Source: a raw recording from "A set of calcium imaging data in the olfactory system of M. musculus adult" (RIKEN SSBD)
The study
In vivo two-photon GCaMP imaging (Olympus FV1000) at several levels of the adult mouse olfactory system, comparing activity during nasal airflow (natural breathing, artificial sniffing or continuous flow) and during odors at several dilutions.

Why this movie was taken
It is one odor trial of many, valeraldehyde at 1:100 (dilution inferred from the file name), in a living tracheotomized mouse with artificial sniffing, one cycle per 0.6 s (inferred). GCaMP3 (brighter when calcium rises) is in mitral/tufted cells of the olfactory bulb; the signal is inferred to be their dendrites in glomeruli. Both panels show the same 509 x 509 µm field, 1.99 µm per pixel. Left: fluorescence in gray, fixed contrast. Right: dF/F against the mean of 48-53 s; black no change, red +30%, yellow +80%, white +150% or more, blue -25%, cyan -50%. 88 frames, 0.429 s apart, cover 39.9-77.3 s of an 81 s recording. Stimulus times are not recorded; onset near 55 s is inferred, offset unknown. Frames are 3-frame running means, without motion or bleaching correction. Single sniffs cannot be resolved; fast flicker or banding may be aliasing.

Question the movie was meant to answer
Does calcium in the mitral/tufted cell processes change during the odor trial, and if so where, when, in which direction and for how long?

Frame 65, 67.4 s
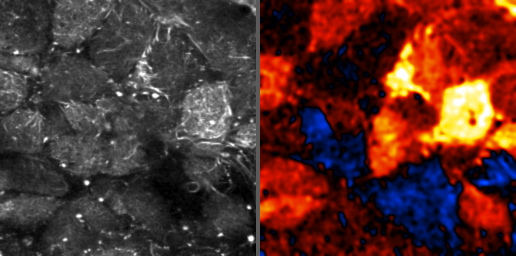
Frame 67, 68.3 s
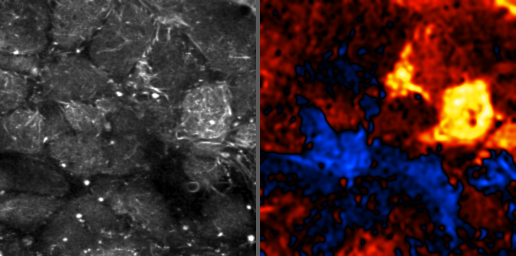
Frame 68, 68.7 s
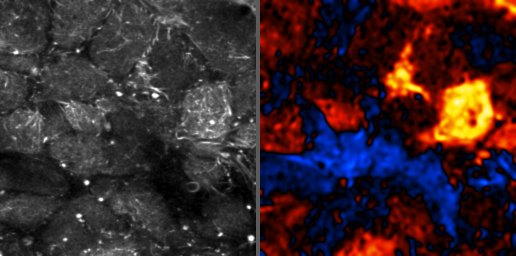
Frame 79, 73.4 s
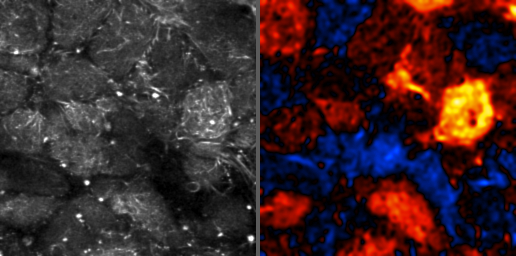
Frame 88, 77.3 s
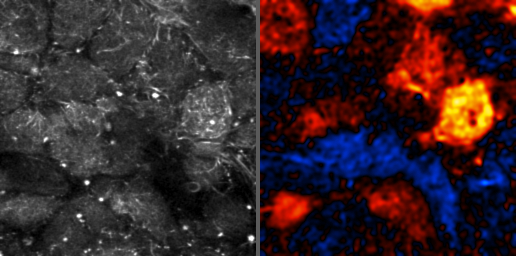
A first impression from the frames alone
One apparently uniform suppressed territory splits at odor offset into a rebounding core and a persistently low rim. Seen: from about 60 to 67.4 s the territory behaves as one area slightly below reference. By 68.3 s its core is at or slightly above reference, and by 71.7 s it is 25-30% up and brighter in raw fluorescence, while adjoining dark tissue stays about 10% low with a sharp curved border. The notes report this event; the new point is that odor-period activity hides the functional boundary and offset reveals it. Inference: the core may hold tufts with off-excitation after inhibition is released, while the rim contains juxtaglomerular cells, fibers or another poorly labelled unit. Residual low-concentration odor could also excite the core after desensitization or depolarization block ends.

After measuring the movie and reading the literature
Silenced smell glomerulus lights up when odor ends
In three of three trials in one mouse, one olfactory glomerulus brightened briefly to an odor, dimmed while the odor lasted and brightened again when it ended, while dim tissue beside it stayed low; the border between them was already visible before the odor.

Glomeruli are the units in which mitral and tufted cells receive receptor-neuron input. The first reader saw an area that looked uniformly suppressed during valeraldehyde and split at offset into a rebounding core and a low rim, and inferred a boundary hidden by odor activity.

What cannot be tested here comes first: no blank, other odor, dilution, z-stack or axon imaging exists in the set, so the cause stays open.

The rebound is real in 3 of 3 trials of one glomerulus. The core rises about 115-130% at onset, sits 13-15% below rest at 62-67 s, then reaches +43, +45 and +61% after offset, while the rim stays 19-34% low. Trials 2 and 3 were not used to draw the masks. The rise begins as sustained ON glomeruli fall and is declining by 77 s. Drift is at most 0.6 pixel and registration leaves the result. Three-frame averaging cannot make a rebound lasting over 8 s, and it is present in raw units (core +19 to +25, rim about 0).

The 'hidden boundary' is not supported. The border follows a dark septum in the resting image, and core and rim differ almost threefold in resting brightness. Whole odor-period traces separate them in unseen trials and places at AUC 0.82-0.98, against 0.35-0.70 before stimulus and 0.39-0.85 for arbitrary splits of a single region; one of six tests lies within that control range. The rim decays later in 3 of 3 trials, by 0.27-0.42 s, less than a frame.

Evidence for the first reader: in the sag alone separation is modest (0.64-0.88), and unsupervised clustering finds the border only after offset (0.97-0.99 against 0.12-0.16). So offset makes an existing border conspicuous. How alike the two look in the odor also depends on scaling: -8 and -9% with the detector offset left in, -15 and -29% with a darker black level.

Best reading: a glomerulus with an on-sag-off response beside a separate dim unit. Whether the rebound is release from inhibition or recovery of silenced receptor neurons is inference; the slow rise does not decide it. Vessel absorption in the rim is less likely, since the darkest nearby patch is only -4 to -13% after offset.

The nearest paper opened, PMC3578271, reports OFF glomerular regions (2% of 91) and rebound firing after odor inhibition; PMC8059884 reports biphasic glomerular input. What is left is one more case, in mitral/tufted GCaMP, with three phases. The source paper was not found (a check has no text).

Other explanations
1. One functional unit split by offset (first reader). For: 2-means ARI 0.12-0.16; sag-only AUC 0.64-0.88. Against: resting septum, whole-odor AUC 0.82-0.98. About 15%.
2. Movement or focus shift. For: about 0.5 px drift in the trial; axial shift untested. Against: registration leaves the result; opposite steps at offset in 3 of 3. About 3%.
3. Vessel absorption as a major cause of the rim's lasting dimness. For: dark area, slow recovery. Against: the darkest nearby patch (155,148) is only -4 to -13% after offset; the rim's extra offset drop is fast. About 15%; cannot explain the core.
4. Release from inhibition. For: synchronous with offset, after a dip; rebound known in inhibited juxtaglomerular neurons. Against: 3-4 s rise is slow for simple rebound.
5. Recovery from receptor-neuron silencing. For: strong stimulus, brief ON, slow rise, later decline. Against: no dilutions; in the source read, silencing is mainly in OMP-null neurons.

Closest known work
Nearest: PMC3578271 (passages opened). Two-photon calcium imaging in mouse: of 91 responding glomerular regions 87% ON, 11% INHIBITED, 2% OFF; OFF latency followed stimulus duration; 4 of 7 inhibited neurons fired above baseline after odor. Same: offset excitation and rebound after suppression. Differs: dye imaging of juxtaglomerular layer. Left as new: an ON-sag-OFF sequence in one GCaMP3 mitral/tufted glomerulus beside a persistently low neighbor, in 3 trials.
PMC8059884 (passages opened): mitral/tufted glomerular glutamate, 7.2% suppressed and 3.5% biphasic glomerulus-odor pairs. Same: biphasic glomeruli. Differs: no offset rebound in passages read.
PMC7198493 (passages opened): receptor-neuron silencing by sustained depolarization, mainly without OMP. Candidate mechanism only.
PMC6397952 (passages opened): some mitral/tufted cells respond to concentration decrements. Differs: not glomerular imaging.
PMC3610170 (passages opened): awake offset responses from sniff bursts; unlikely here, sniffing is artificial (inferred).
PMC4585128, PMC4219419, PMC5719977: opened for offset terms, no match. PMC8127944, PMC4863144: opened, nothing on offset rebound in passages returned.

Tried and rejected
In-plane motion: registration made no difference. Core glow across the rim: rejected, raw rim change about zero. Single-trial chance: rejected, 3 of 3. 3-frame averaging: cannot create a rebound lasting over 8 s, but blurs onset by about 0.4 s and makes the sub-frame decay difference weak. dF/F scaling with the detector offset: does not create the rebound, which is present in raw units, but largely sets how equal the sag looks. Same-pixel classifier dropped for leakage (pre-stimulus AUC 0.69-0.85). Arbitrary-split controls (0.39-0.85) forced me to narrow the odor-period claim. Other areas rise after offset: one near (58,125) in 3 of 3, slower and mainly after 72 s, and several others in one or two trials, so the core is not the only rising region.

